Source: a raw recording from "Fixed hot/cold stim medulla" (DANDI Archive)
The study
The authors image live larval zebrafish while the water flowing past them is warmed and cooled, to ask how neurons of the medulla represent hot and cold. Optical planes were recorded one after another, each during its own run of the same temperature sequence.

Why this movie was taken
It is one plane (index 15) of many from fish 72, 5 days old, nac -/-; Elavl3-H2B:GCaMP6s; it was not chosen for what it shows. The plane is aimed at the medulla but may include neighbouring regions. One grey panel: each small spot is a neuronal nucleus, brighter when its neuron is active. 171 frames, each a 6.3 s average (15 raw frames), 0-1068 s; 0.893 µm pixels. Approximate temperatures: 24.6 °C to 34 s; 19.5 by 80 s; 24.3 by 106 s; 29.4 by 164 s; 28.5 by 196 s; 32.7 about 217-228 s; 31.3 by 320 s; 19.5 by 417 s; 18.4 by 499 s; 24.2 by 544 s; about 31.4 over 668-734 s; 25.5 by 815 s; 18.6 about 928-971 s; 27.8 about 1012-1028 s; 25.6 by 1053 s; 28.4 at end. Smoothed, fixed contrast, gamma 0.75; no motion or bleaching correction; focus may drift; speckle is photon noise; orientation may be rotated or mirrored. Averaging hides fast events.

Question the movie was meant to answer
Does the fluorescence of nuclei in this plane change with water temperature, and if so when, where and in which direction?

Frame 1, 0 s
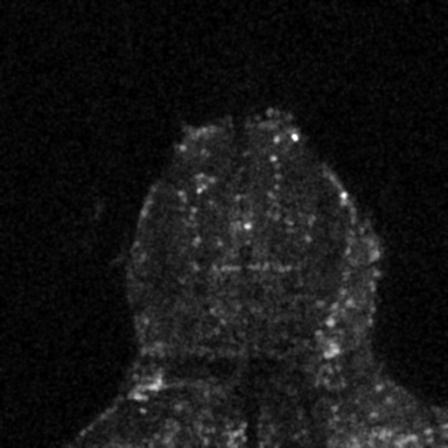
The system is the hindbrain of a 5-day-old larval zebrafish, whose medulla receives temperature information and helps turn it into movement. In other larval zebrafish work, trigeminal sensory neurons sense warmth in the skin and send axons into the hindbrain. There, separate neurons increase or decrease firing with heat, and downstream circuits use those signals to adjust swimming. Spiking lets calcium into a neuron and on into its nucleus, where H2B-tethered GCaMP6s brightens. The nuclear signal is slow, so it suits changes over tens of seconds. Warming and cooling the flow will test whether neurons follow temperature, its rate of change, or neither.

The fish is now at about 24.6 °C, before the first cooling. Most nuclei are dim, while a few stand out near the midline, in loose longitudinal rows beside it, and along one flank. These rows fit the columnar organisation of hindbrain neurons, and the tissue that flares beyond the dark transverse band is probably a neighbouring brain region, perhaps midbrain. The flank cluster could be lateral medulla or a cranial ganglion; its weaker counterpart opposite may reflect a tilted plane. One frame cannot separate active neurons from strong indicator expression, so this is only the baseline.

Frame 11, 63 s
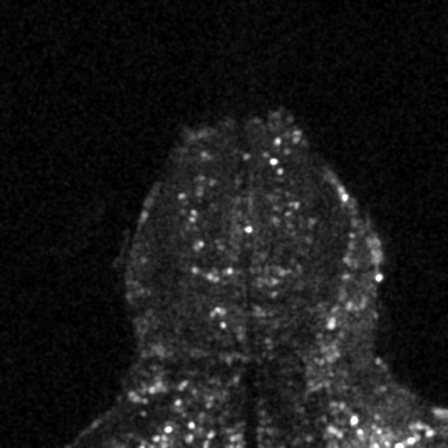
Scattered neurons are probably becoming more active as the water cools toward 19.5 °C, though part of the change began too early to be a cold response. After cooling starts at about 34 s, nuclei brighten progressively in the flared neighbouring region, in the transverse row across the midline and in a small group beyond it. The midline nucleus brightens too, and one at the flank edge flares late. Many neighbours stay dim, which argues against a uniform effect of temperature on the indicator.

These cells could be excited by cold or released from warmth-driven inhibition, and slow nuclear calcium would produce such a gradual build-up. However, some nuclei in the row and the group behind it were already emerging by 19-31 s, while the flank cluster and a nucleus near the narrow end had faded by 13 s. Those early changes fit focus settling or spontaneous activity. Reversal on rewarming would strengthen the case for cold.

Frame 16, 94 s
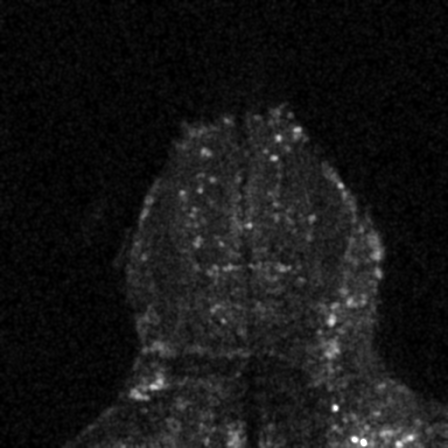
Many neurons reach their strongest signal near the coldest point, about 19.5 °C at 80 s, then dim as the water rewarms. In the transverse row, the small group behind it and the columns beside the midline, nuclei brighten until about 75-82 s and fade clearly by 88-94 s. A chain along one flank follows the same course. This matches cold-excited neurons, or neurons released from warmth-driven inhibition. The nucleus at the flank edge that flared at 63 s is already fading by 75 s, so it could instead respond to falling temperature, or be spontaneously active.

The tissue also moves, but only as the signals peak. It stays within about 0.3 µm from 57 to 82 s, while the nuclei climb, then slides some 2 µm toward the narrow end by 94 s as the dark transverse band broadens and different nuclei replace earlier ones in the flared region. The focal plane has therefore probably changed, perhaps through thermal movement of the preparation, so some nuclei may have left focus rather than fallen silent. This confounds reversal on rewarming as a clean test, but it does not explain the late build-up.

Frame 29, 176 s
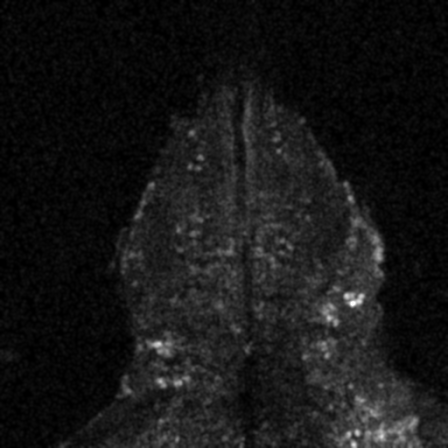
The plane is now passing through a different layer of the hindbrain, so most of this interval's change is probably tissue displacement rather than altered firing. Between 94 and 119 s, as the water warms, the bright transverse row breaks up, the dark transverse band loses definition, and the midline opens into a dark slit flanked by paired stripes, probably densely packed nuclei along the ventricle or midline.

A compact cluster of neurons at one flank brightens from 107 s and is strong by 119 s, which would suit heat-excited cells. However, around 151 s it dims just as the anatomy partly reverts and the row faintly reappears, though the water should still be warming toward 29.4 °C. Both then swing back by 176 s. Focus could therefore explain the cluster, although a real warm response may be mixed in. The same partial return suggests that the row's earlier fading was at least partly loss of focus.

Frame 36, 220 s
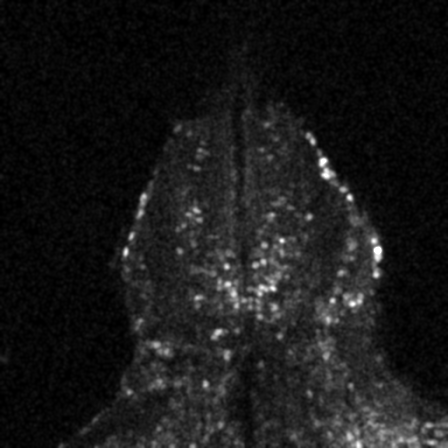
Rapid heating toward 32.7 °C is accompanied by a brief burst of hindbrain activity, the best candidate so far for a response to warming. Through 207 s, as the water eases to about 28.5 °C and begins to reheat, most nuclei stay dim. Small groups on both sides of the midline brighten by 214 s, and by 220 s dozens of nuclei stand out in an arc across the midline, along with chains at both lateral margins; the arc's signal nearly triples within one 6 s average. This steep, bilateral onset suits a shared heat drive, but a bout of swimming or struggling could also produce it.

Passage through focus is an unlikely explanation. The tissue had shifted between 188 and 207 s, when the narrow end receded, but much the same anatomy at 113, 138 and 195-201 s showed no arc. The arc lies between the transverse row and the group behind it, in a different pattern from the nuclei that brightened on cooling, so most of its neurons are probably a separate set. The compact flank cluster is dimmer than at 188-195 s despite the heating, which weakens my earlier suggestion that it is heat-excited.

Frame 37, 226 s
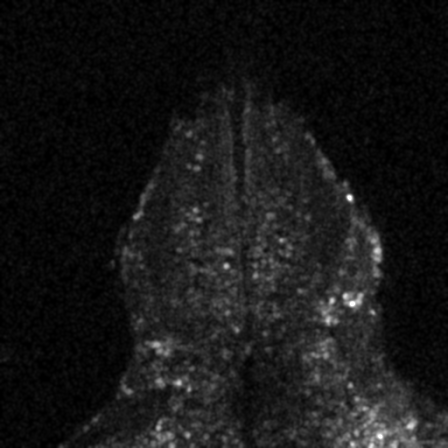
The burst of hindbrain activity ends almost at once, while the water is still near its 32.7 °C peak, so these neurons do not report heat in a sustained way. The arc across the midline and most of the chains along both lateral margins return close to their earlier level within one 6 s average. That favours a brief volley, whether triggered by fast warming or part of a swim or struggle. Nuclear indicators clear slowly, but a nuclear GCaMP3 in cells halved in about 2 s (PMC4244806), so clearance could account for much of the loss, although GCaMP6s is slower.

A depth shift probably adds to it. The midline slit and its paired stripes sharpen and extend toward the narrow end, and different nuclei appear in the flared region. This movement continues the gradual change since 207 s rather than being a sudden slip, and the narrow end had extended this far at 119-126 s. My reading of the arc as a response to warming still stands, but as a transient one. The compact flank cluster, one nucleus beside the midline and one at the flank edge stay bright in place. The cluster's steadiness still gives no clear sign of a response to this heating.

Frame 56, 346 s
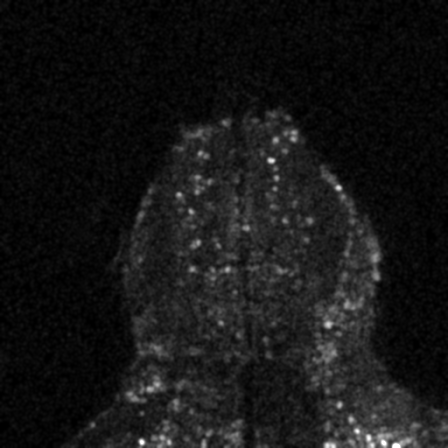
Hindbrain neurons in longitudinal columns are probably becoming more active as the long cooling begins, and this time the tissue holds stiller. Up to about 289 s, with the water easing only slightly from 32.7 °C, displacement still dominates: the narrow end recedes, the midline slit softens and the transverse row re-forms. The return of that row while the water is still warm supports focus, rather than cold, as a main cause of its coming and going.

From 308 s the same nuclei can be followed. Those in the columns and near the narrow end brighten modestly by 327 s and more clearly by 346 s, on both sides, and some in the flared region join late. Cooling starts around 320 s, so these cells could detect falling temperature or be released from warmth-driven inhibition. The midline nucleus and the flank cluster change little after 289 s, which argues against a uniform effect of temperature on the indicator. The midline still softens slightly, though, so slow focal drift remains possible; brightening that continues toward 19.5 °C would favour cold.

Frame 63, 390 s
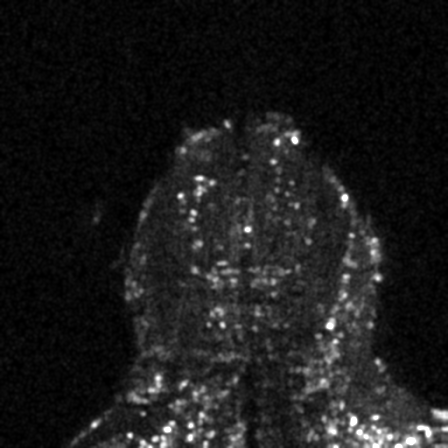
Cooling probably keeps recruiting hindbrain neurons, now strengthening the case for cold excitation or release from warmth-driven inhibition. As the water falls from roughly 28 to 23 °C, nuclei in one longitudinal column brighten in place by 364-377 s, while the midline nucleus rises sharply by 377 s and stays bright. A nucleus in the flank cluster also climbs and holds, and the flared region gains active-looking nuclei on both sides throughout. The midline nucleus brightened during the first cooling too, so a repeatable response is plausible. Because it and part of the flank cluster now respond, my earlier use of their steadiness against a uniform indicator effect no longer holds, although many neighbours remain dim.

Not every early responder keeps going. The chain of nuclei in the opposite column, near the narrow end, is brightest around 352-364 s and fades from 371 s, at about 25 °C, although the water is still cooling steadily. Its neurons could adapt, prefer intermediate temperatures or leave focus, since the tissue slides about 1 µm sideways between 364 and 390 s. Over the same period extra rows emerge around the transverse row and a chain sharpens along the flank, so a slow depth shift may contribute, and cooling cannot yet be separated from absolute cold.

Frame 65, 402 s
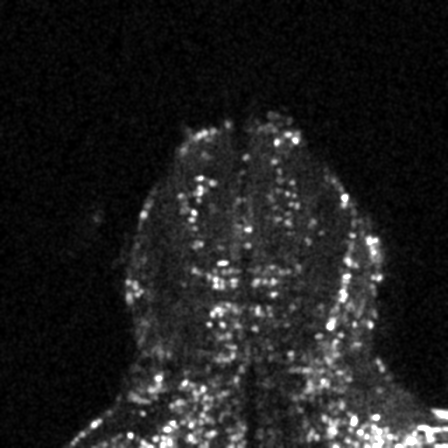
Cooling toward about 21 °C is probably activating neurons in several parts of the hindbrain together. Nuclei in the transverse row, in the group behind it and along the flank chain brighten step by step at 396 and 402 s while staying in place, and a cluster at the opposite margin joins them. The row and the group also peaked near this temperature in the first cooling, so a repeated cold response is plausible. The water has been falling since about 320 s, but these cells began to rise only around 371-377 s, near 25 °C, and climb most steeply here. They may therefore depend more on absolute cold than on the cooling itself, although slow nuclear calcium would also delay them.

Not every neuron follows: the midline nucleus dims slightly and one nucleus beside a column fades, which argues against a uniform rise in indicator brightness. Focus remains a rival, since nuclei also sharpen or newly emerge in the column opposite and behind the group, and the row has reappeared in warm water before. The tissue moves less than half a micrometre, however, so sideways motion is not the cause.

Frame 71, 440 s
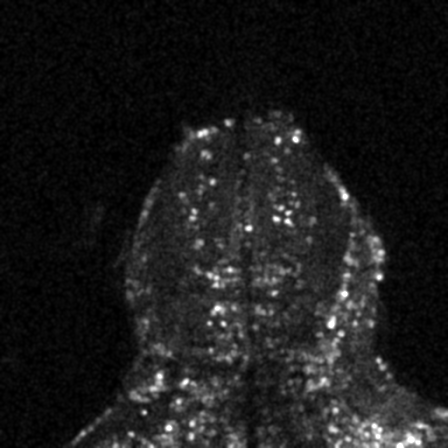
Hindbrain neurons recruited by cooling peak as the water reaches 19.5 °C, then lose activity while it stays cold, which suggests many respond to falling temperature or adapt to cold. The transverse row, the group behind it and the flank chain keep climbing to about 408-415 s, with the cluster at the opposite margin cresting at 408 s. All start to dim by 421-427 s and fall progressively through 440 s, although the water levels off at 417 s and then drifts only slightly lower. This weakens my suggestion at 402 s that they depend more on absolute cold. A decline over some 25 s is slower than the indicator alone should need to clear, so firing itself probably subsides gradually.

The responses are mixed: a few neurons in one column beside the midline brighten to about 421-427 s and stay fairly bright, while the midline nucleus dims only slightly, as a sustained cold signal might. Focus could still contribute, because the flared region also dims and the row's nuclei fade unequally, one almost vanishing, but the tissue moves only about half a micrometre.

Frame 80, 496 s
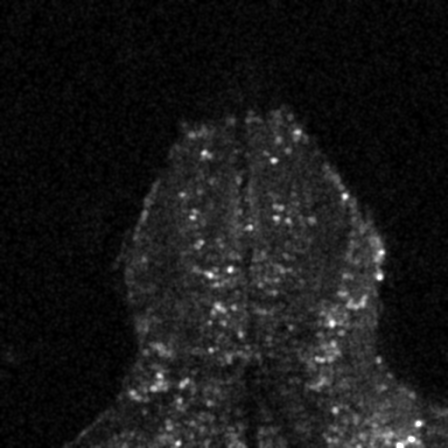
Much of the hindbrain activity that rose during cooling keeps subsiding in steady cold, as expected of neurons that adapt or respond mainly to falling temperature. Most of the drop comes by 452 s: the transverse row and the group behind it dim, and a bright flank-chain nucleus nearly disappears. After that they change little or fade slowly, though the water barely cools further, toward 18.4 °C. Typical nuclei lose about four fifths of their cooling rise while the water stays cold.

My suggestion at 440 s of a sustained cold signal now looks weaker, because the column neurons beside the midline fade by 496 s and the midline nucleus drops steeply by 452 s, recovering only partly by 484 s. A few neurons do persist, including two in the row, one in the flank chain and those at the flank edge; they could be tonically active or simply express more indicator.

A depth shift probably contributes. A small flank group emerges by 452 s as its neighbour vanishes, nuclei near the narrow end exchange prominence, and the midline slit sharpens late. Bleaching is an unlikely cause, because most of the loss takes only about 30 s.

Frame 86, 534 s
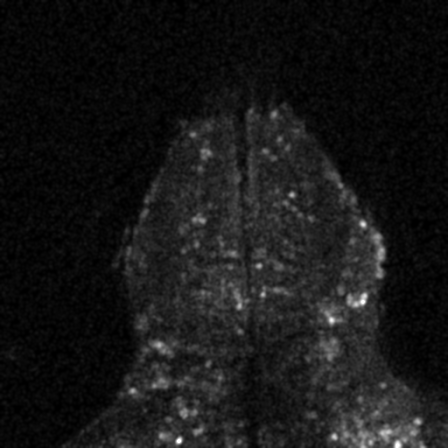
Rewarming is probably displacing the hindbrain to another depth again, so the neurons' dimming cannot be read simply as the end of a cold response. As the water climbs from about 18.4 °C at 499 s to roughly 23 °C, the group behind the transverse row fades by 515 s and most of the row by 528 s, as cold-excited neurons would. Yet the midline slit and its paired stripes sharpen over the same period. The first rewarming brought the same anatomical change, which suggests that temperature itself moves the preparation.

At 528-534 s other neurons brighten on both sides of the midline, in a thin arc where the burst of 220 s lay and in a partly matching pattern. They may be a weaker recurrence of that burst, now at only about 23 °C, which would suit warming or a movement bout better than a heat threshold; a changing focus could add to it.

One small flank cluster brightens by 534 s, while a bright nucleus next to it holds nearly steady. The cluster also rose on the first rewarming, but its brightness has followed the extension of the narrow end each time, so the shift explains both rises more simply than heat excitation. A neuron near the narrow end brightens at 515-521 s and then fades, which fits either brief activity or passage through focus.

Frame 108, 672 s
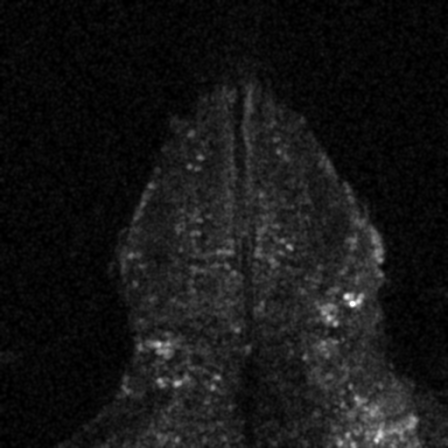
The hindbrain neurons show no clear, sustained response to this warming, while the tissue moves between at least two depths as the water goes from about 24 °C at 544 s to 31.4 °C by 668 s. The narrow end and midline slit extend by 559 s, retreat by 603 s and extend again by 672 s. Parts of the transverse row return at 603 s and then fade, and a curved flank group shows only at 559-578 s, so depth probably explains much of their change.

Some neurons were probably briefly active. A faint arc across the midline doubles in brightness at 603 s and is gone by 609 s, with little change in anatomy; its pattern resembles the arc of 534 s, and only partly the burst of 220 s. The water is steady near 25 °C, so this weak event looks spontaneous or tied to a movement. One neuron beside the midline is bright at 603-609 s, dimmer at 628 s and lost by 647 s; it did not stand out at 534 s, when the anatomy looked similar. A pair toward the flared region fades from 559 to 578 s with little displacement, then partly returns by 672 s.

The compact flank cluster dims by about a third at 641 s, while the narrow end is retracted and the water is warming, and recovers as the narrow end extends again. This weakens my 534 s case for heat excitation further and points to focus.

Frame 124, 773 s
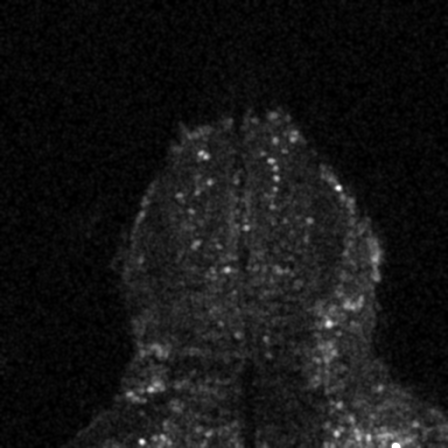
Cooling probably recruits neurons in the longitudinal columns again, the strongest repeat so far of the response to falling temperature. After the water leaves 31.4 °C at about 734 s, a column beside the midline strengthens faintly by 754 s and stands out as a chain of nuclei by 773 s, as does a midline nucleus. Columns also brightened early in the previous cooling, while the water was still warm, so falling temperature fits better than absolute cold.

Focus is still a rival: nuclei emerge at the narrow end over the same interval. However, that end had mostly receded by 722 s, in steady warmth, so tissue movement is not tied directly to current temperature as I suggested at 534 s; delayed mechanical settling is possible.

The flank cluster dims by 773 s while a neighbouring nucleus stays bright; it dims in step with the receding narrow end, so defocus is likelier than lost warm drive. A row in the flared region brightens at 691-710 s, dims by 716 s and partly returns at 735-748 s, led by one nucleus, as cooling begins. It therefore follows neither steady warmth nor cooling simply, and was probably spontaneous activity or passage through focus.

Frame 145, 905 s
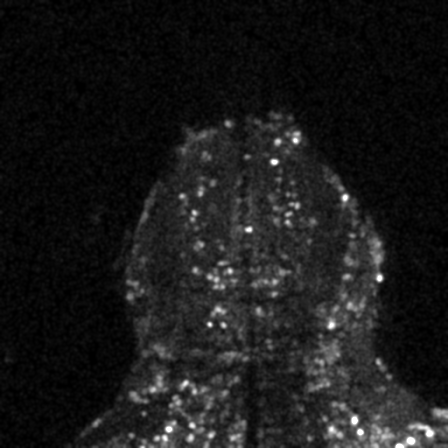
Cooling toward about 20 °C probably activates neurons across the hindbrain and the flared neighbouring region, the clearest repeat of the earlier cold-associated response. The transverse row and the group behind it rise slightly around 810-829 s and settle again by 861 s. Cooling resumes at about 872 s: one or two nuclei of the group emerge by 880 s, and by 905 s both populations are much brighter, together with a cluster at the opposite margin, a flank-edge nucleus and many cells in the flared region. The midline nucleus climbs from 873 s. Similar sets rose near 19.5-21 °C in both previous coolings, so these cells probably need low temperature while it is still falling; slow nuclear calcium or a struggle bout could also shape this late surge.

The columns support sensitivity to falling temperature. Most of their nuclei brighten through 823 s, then fade by 836-861 s, just as fast cooling gives way to a slow drift from 25.5 to 24.2 °C, with the outline almost still. Several in one column brighten again by 905 s once cooling resumes. The chain in the other column does not fully return; it also faded partway through the previous cooling, near 25 °C, so it may prefer intermediate temperatures, respond to cooling onset or leave focus. Different column nuclei appear at 905 s, so focus may still contribute. The compact flank nucleus stays bright, while many cells remain dim, arguing against uniform indicator brightening.

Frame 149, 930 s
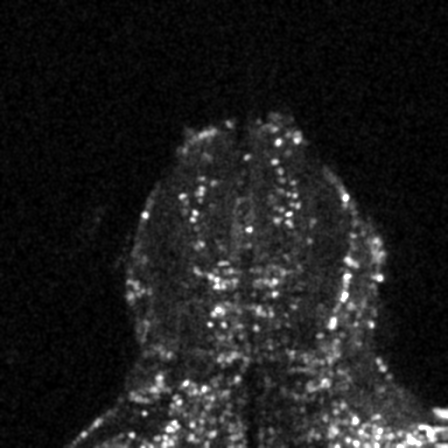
Continued cooling, from about 20 to 18.6 °C, is probably still raising neuronal activity, with the flank chain now joining the cold-associated set. Its nuclei start to stand out at 911-917 s and are strong by 924-930 s, after the main rise of the transverse row and the group behind it, which strengthen mostly by 917 s and then hold. The chain also brightened in both earlier coolings, so a repeatable cold response is plausible, and its stepwise rise suits slow nuclear calcium. Its lag could reflect a lower temperature threshold or a later position in the circuit.

Focus remains a strong rival. The chain sharpens out of diffuse haze, the compact flank nucleus elongates as if a neighbour has entered the plane, and extra nuclei emerge in the columns, behind the group and at the opposite margin. The midline nucleus dims, so neurons are not all brightening together. If the row and chain fade as the water now settles near 18.6 °C, as after the second cooling, that would favour adaptation or sensitivity to falling temperature.

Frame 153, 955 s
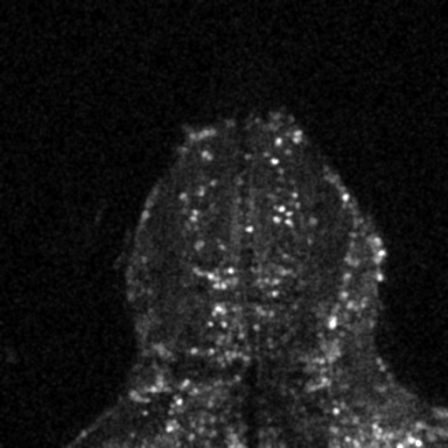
Neurons that rose during cooling are losing activity while the water stays near 18.6 °C, the outcome I said would favour adaptation or sensitivity to falling temperature. The flank chain dims in place from 936 s and most of it is weak by 955 s. The cluster at the opposite margin and much of the flared region fall at least as far, losing roughly two thirds or more of their rise, while the transverse row and the group behind it subside more gradually, by about a third or less. The same set faded at steady cold after the second cooling, so the decline is probably repeatable. It takes longer than the indicator alone should need to clear, so firing itself probably subsides.

The decline is uneven: the compact flank nucleus, the midline nucleus and several flank-edge cells stay bright, as do a few column nuclei while their chain neighbours fade. They could carry a sustained cold signal, fire tonically or express more indicator.

Focus still contributes, since the midline stripes sharpen slightly and new nuclei appear behind the group by 942 s and near the narrow end by 949 s. The outline barely moves, however, so any shift is mainly in depth.

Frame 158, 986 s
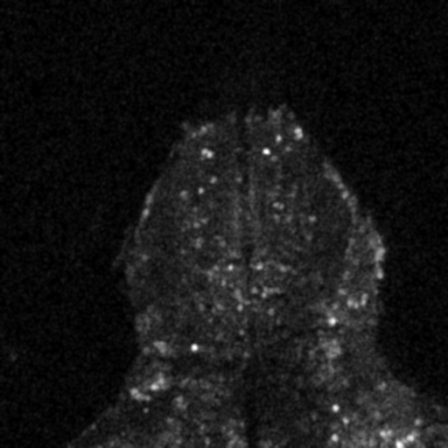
Rewarming is probably quieting cold-associated neurons while again shifting the hindbrain in depth, so their dimming does not cleanly mark the end of a cold response. The transverse row and the group behind it hold through 974 s, then fade steeply by 986 s as the water warms from 18.6 °C toward about 21 °C. The group has already lost much of its signal by 980 s, when the water is only about 19.3 °C, so the start of warming or the shift matters more than any high temperature. The column cluster, flank-edge cells and flared region dim too. The midline slit sharpens and the tissue slides about 2 µm toward the narrow end by 986 s, as on earlier rewarmings. New nuclei beside the midline at 967-974 s, near where the earlier arcs lay, appear while the outline is almost still, so they may be firing rather than only entering focus.

The midline nucleus fades by 967 s in steady cold, which weakens my 955 s suggestion that it carries a sustained cold signal, unless it left focus. One neuron near the dark transverse band brightens from 967 s, peaks by 980 s and stays bright while its neighbours fade. Its rise starts too early to be a warm response, so spontaneous activity or entry into focus is likelier. A nucleus at the opposite margin flares at 967-974 s, then fades.

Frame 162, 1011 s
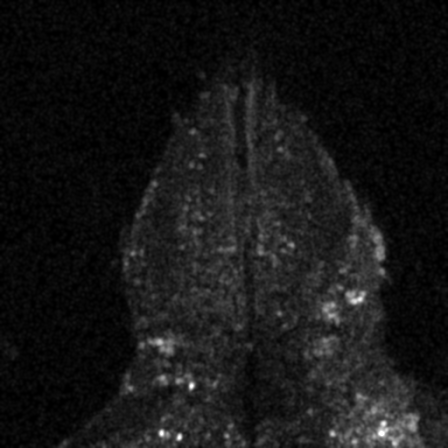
Rewarming coincides with a brief burst of hindbrain activity, followed at once by another depth shift. The transverse row and the bright neuron near the dark band keep dimming at 993 s. By 999 s, at roughly 24 °C, many neurons stand out in an arc across the midline, in chains at both lateral margins and in the flared region. Some of the arc's nuclei were already visible in place at 993 s and then about double. By 1005 s most are gone, and the narrow end and midline slit have extended.

This repeats the sequence at 220-226 s, in a closely similar pattern and so probably in many of the same neurons, but at a much cooler temperature, so warming or a swim or struggle fits better than a heat threshold. A struggle could explain both burst and displacement. Passage through an intermediate depth is unlikely on its own, because similar anatomy at 584-597 and 641 s showed no such arc. The loss is probably part clearance of nuclear calcium and part displacement.

The compact flank cluster is brighter from 1005 s and still bright at 1011 s. It has risen with every extension of the narrow end, whatever the temperature, so focus accounts for this better than heat excitation.

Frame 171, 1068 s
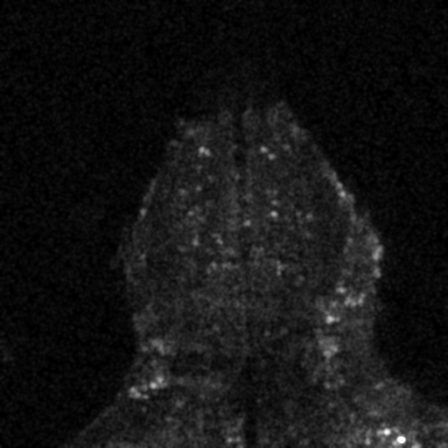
The hindbrain shows no widespread response to this small warm–cool–warm cycle, and a slow depth shift then hides much of what follows. Through 1030 s, near 27.8 °C, most nuclei hold steady, but a bright neuron in the flared region dims and is lost by 1043 s, so its activity does not simply follow warmth. One neuron beside the midline, faint at 1043 s, flares by 1049 s while its neighbours stay put. That is probably real firing, perhaps triggered by cooling toward 25.6 °C, but one event could be spontaneous.

The compact flank cluster is weaker on the warm plateau at 1018-1030 s, brightens to 1043-1049 s as the water cools, then dims from 1055 s as it rewarms to 28.4 °C. This is the opposite of heat excitation. The narrow end recedes throughout and the midline slit softens from 1055 s, so the cluster has probably passed into and out of focus.

Overall, repeated brightening of the transverse row, nearby group and flank chain during cooling is the best evidence for temperature responses. Brief arc-shaped bursts during fast warming are the best sign of a warming response, though a movement bout could drive them. Sustained heat excitation remains unproven, and tissue motion confounds rewarming most.

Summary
In larval zebrafish, temperature signals from the skin reach hindbrain neurons that help adjust swimming. Spiking raises nuclear calcium, which H2B-GCaMP6s reports slowly. Here, the most repeatable activity accompanied cooling. Neurons in the transverse row, the group behind it and the flank chain brightened in all three coolings, peaking near 75, 415 and 930 s, each time near 19-20 °C. Of the 120 most prominent nuclei at the second peak, 105 had risen at least 1.5-fold and 82 did so in every cooling. Neurons in longitudinal columns rose earlier in the longer coolings (327-346 and 754-773 s). Much of the late-rising set then dimmed in steady cold (421-452 and 936-955 s), as expected if these neurons adapt or need falling temperature. Many neighbours stayed dim, so the indicator did not brighten uniformly.

Warming gave no sustained response, but brief bursts crossed the midline at 220 and 999 s, during or just after fast warming, and a weaker one at 534 s. The tissue shifted in depth on warming, notably by 119, 528 and 1005 s, replacing one set of nuclei with another. By 1068 s the row was dim again.

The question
Yes, for cooling. Fluorescence rises in a subset of nuclei late in all three coolings, in the transverse row, the group behind it, the flank chain and parts of the flared neighbouring region. The clearest evidence is 396-415 s and 880-930 s, with little change in outline; 0 s and 905 s show the contrast. Two other planes of this fish, each recorded in its own run, rose and fell at nearly the same times, so a focus change in this plane alone is unlikely to explain it, and a plane from another fish brightened mainly in warmth instead. Dimming at 421-452 and 936-955 s, before rewarming, favours sensitivity to falling temperature or adaptation over a simple temperature readout. Sustained heat excitation is unproven: the flank cluster's brightness followed depth, not temperature. Depth shifts still affect single nuclei, so cell-by-cell tuning cannot be settled here.

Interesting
1. Neurons across the midline arc and both margins lit up together at 220 and 999 s, at 32 and 24 °C, in closely matching patterns, and more weakly at 534 s. Similar anatomy at other times showed no such arc, and two other planes of this fish brightened abruptly within about one frame of all three times. This suggests fast warming triggers a brief volley, perhaps a swim or struggle that also moves the tissue. Confidence is moderate for real firing and low for the trigger, because a weak arc also appeared at 603 s in steady water. Tail recording with simultaneous volumetric imaging would test this.

2. Recruitment seemed ordered: columns early in the longer coolings, the row and group later, and, in the last cooling, the flank chain after them. Many column nuclei faded when cooling stalled (836-866 s), and several returned when it resumed (by 905 s), as expected of neurons sensing falling temperature. One column chain instead faded near 25 °C in both longer coolings, so it may prefer intermediate temperatures or have left focus. Confidence is moderate. Cooling steps and ramps of different speeds, with motion-corrected volumes, would separate these.

3. In steady cold, most of the set faded, typically by about four fifths of the rise after the second cooling, while a few row and flank neurons persisted (496, 955 s). They might encode sustained cold, fire tonically or express more indicator. Confidence is low. Long cold holds, repeated baselines and a calcium-insensitive nuclear reference would distinguish these.

